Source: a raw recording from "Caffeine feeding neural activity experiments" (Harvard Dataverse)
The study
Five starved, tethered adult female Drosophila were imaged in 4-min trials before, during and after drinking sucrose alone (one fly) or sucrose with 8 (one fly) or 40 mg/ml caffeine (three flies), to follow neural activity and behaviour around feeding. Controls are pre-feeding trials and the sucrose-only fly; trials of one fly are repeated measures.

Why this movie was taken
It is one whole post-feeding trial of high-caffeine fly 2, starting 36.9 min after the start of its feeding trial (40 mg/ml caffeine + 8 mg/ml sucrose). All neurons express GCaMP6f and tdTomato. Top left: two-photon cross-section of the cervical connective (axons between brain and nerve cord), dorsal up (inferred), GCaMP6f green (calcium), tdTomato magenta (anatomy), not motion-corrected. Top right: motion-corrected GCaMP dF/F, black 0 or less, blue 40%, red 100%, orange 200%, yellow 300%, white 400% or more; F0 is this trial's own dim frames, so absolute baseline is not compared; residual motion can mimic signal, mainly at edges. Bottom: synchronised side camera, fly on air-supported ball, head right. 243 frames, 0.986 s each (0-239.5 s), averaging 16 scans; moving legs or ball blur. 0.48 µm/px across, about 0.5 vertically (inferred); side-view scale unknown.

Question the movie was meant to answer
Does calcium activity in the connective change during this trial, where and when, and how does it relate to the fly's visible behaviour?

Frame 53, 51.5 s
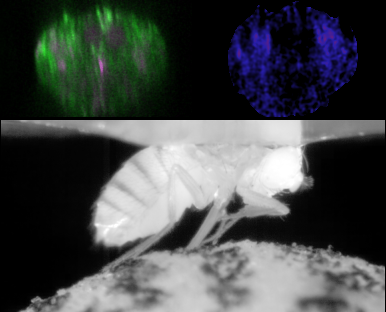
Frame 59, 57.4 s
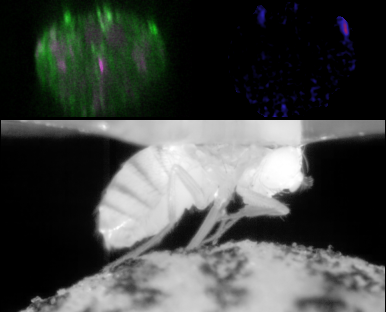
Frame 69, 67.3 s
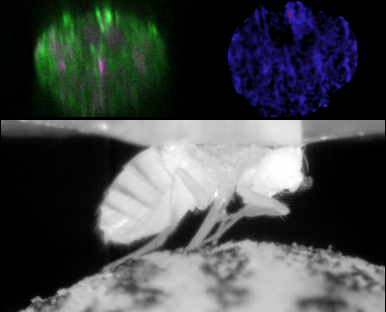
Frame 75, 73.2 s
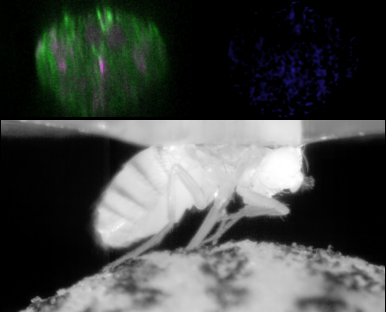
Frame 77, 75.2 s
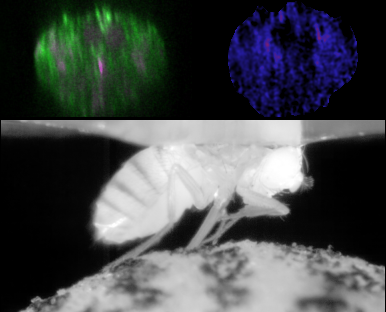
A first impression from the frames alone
Flank bursts grow over about two minutes and culminate in excretion. Seen: flank episodes strengthen overall, from mostly about 40% at 51 s and 30-50% at 75 s, to foci of 150-200% around 101-109 s, 200-300% at 115 and 146 s, and 300-400% at 171 s, just before the droplet appears. The trend is not strictly monotonic and the columns dip between peaks. Bleaching would normally weaken raw signal. Inference: this could be a build-up of visceral drive, such as growing hindgut filling or repeated failed expulsion attempts, rather than unrelated arousal events. A slow rise in excitability from caffeine is an alternative. The notes describe each burst but do not treat the series as one ramp.

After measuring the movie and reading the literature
Neck-nerve bursts precede the known caffeine wave
In one fly that had drunk strong caffeine half an hour earlier, brief bursts in left and right nerve fibres of the neck grew for about a minute, levelled off, and then gave way to the whole-nerve activity wave already described in the source study; one drop was excreted as that wave rose, but a build-up to excretion is not shown.

One fly, one wave and one droplet were available, so a link between bursts and excretion cannot be established here; several measurements speak against it.

About 38 minutes after drinking 40 mg/ml caffeine, this fly shows calcium bursts in paired axon columns beside two large round profiles in the neck connective. Column burst peaks rise from 21% at 51 s to 123% at 118 s (6 bursts), flanks from 20% to 51% (7 bursts). Then growth stops: peaks at 114-163 s are 123, 69, 127 and 76%. The last rise is separate, from 62% to 231% in about 12 s. Raw green follows the same course, 2.7-fold at the two large bursts and about 4-fold at the end, while tdTomato rises at most 19% and 29%, so drift, bleaching and F0 do not explain it.

That last event is the caffeine wave of the source paper. Columns rise, flanks follow by 1-2 s, ventral axons by about 6 s, and the round profiles, probably giant fibres, peak last. The paper reports this order, a rigid pose and the >29 min delay. Not everything fits: two lateral foci reach half-rise slightly before the columns, and a midline spot jumps to 243% at 163 s, before the wave.

The droplet appears at 172.2 s, 3-4 s after column half-rise. For a visceral build-up: large abdominal movements rise from 3.8 to about 12 per minute when bursts begin, and stop after the droplet. Against it: column level does not follow the abdomen at 51-161 s (r = -0.16), and columns climb again to 165% without a second droplet. The stillness also fits the published rigid pose.

Are the bursts abortive starts of the wave? With the preceding trough subtracted, 2 of 9 burst maps resemble wave onset at r = 0.70 (0.72-0.73 in raw green with baseline brightness removed); the other 7 reach only 0.27-0.53. Whole-map matches of 0.93-0.94 mislead, since non-burst windows reach 0.90. The idea is plausible for the two largest bursts and untested beyond this fly. The opening pattern resembles the post-wave state (0.60-0.67), so recovery from an unseen earlier wave is a live alternative.

None of 4 other movies shows the ramp or a wave, but none is a high-caffeine trial later than 29 min. The wave is published; pre-wave bursts are absent from the text I read, though its traces, which I could not see, may show them. Whether the calcium reflects spiking or store release remains open, as the authors say.

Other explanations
1. Visceral build-up or failed expulsion attempts, about 15%. For: large abdominal movements rise from 3.8 per min (2-50 s) to 12.0 (50-120 s) and 12.9 (120-162 s), then 0 per min after the droplet (176-240 s). Against: column level does not follow abdominal position or movement at 51-161 s (r = -0.16 and -0.30); movement rate does not climb further while bursts double; columns rise to 165% after emptying without another droplet; activity spreads over the whole connective. The fall in movement also fits the paper's rigid pose. Hindgut filling not visible.
2. Posture or reafference from sustained flexion, about 10%. For: columns correlate with tip position at 161-175 s (0.76) and 175-240 s (0.51). Against: -0.47 and -0.16 earlier.
3. Independent arousal or motor bursts whose sizes happen to increase, about 25%. For: plateau after 118 s, only 9 bursts, 7 of 9 increment maps match the wave weakly. Against: the two largest share an increment pattern with wave onset.
4. Recovery from an unseen earlier wave, about 25%, overlapping the main reading. For: opening pattern resembles the post-wave state, then near zero. Against: after the observed wave columns recover in about 30 s, not 100 s.
5. Motion, focus, bleaching or F0 artefact, <5%.
6. Spreading-depolarization-like ionic event: cannot tell; neither potassium nor voltage recorded.

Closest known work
Nearest, opened: PMC9411199. Same experiment, dose, time, wave and order. Left as possibly new: a minute of growing bursts, then a plateau, before 1 wave in 1 fly, with 1 droplet on its rising phase.
PMC4244571 (opened, passages): larval defecation; hindgut and anal-sphincter motor neurons fire in about 38 s cycles, a sensory neuron responds to anal opening. Differs: larva, identified neurons, no connective signal; says adult defecation lacks a robust rhythm.
PMC10076225 (opened, passages): ascending neurons convey self-motion and discrete actions; excluded neurons with major abdominal-ganglion innervation, so excretion-related axons untested.
PMC8044138 (not opened, abstract): mouse seizures culminate in spreading depression; other species and tissue.
PMC5579280 (not opened, abstract): spreading depolarization in locust CNS at chill coma; a wave-like analogue only.

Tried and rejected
F0, focus or bleaching as cause: rejected. One monotonic ramp over 51-165 s: overall rho positive (columns 0.87, flanks 0.68) but carried by 51-118 s; rho 0 at 114-163 s.
Corrected on re-check: I had written that abdominal movements were as frequent in the first 50 s; large ones were three times rarer (3.8 versus 12.0-12.9 per min). I had also used whole-map correlations of 0.92-0.94 as evidence of a shared pattern; non-burst windows reach 0.90, so trough-subtracted values (0.70 in 2 of 9, 0.27-0.53 in 7 of 9) replace them. The statement that smaller bursts recruit progressively toward the wave pattern is dropped.
Droplets elsewhere: none, weak detector. Another trial of this fly: refused. The tipy trace was constant from poor thresholding and unused. Literature searches gave no report of this sequence.

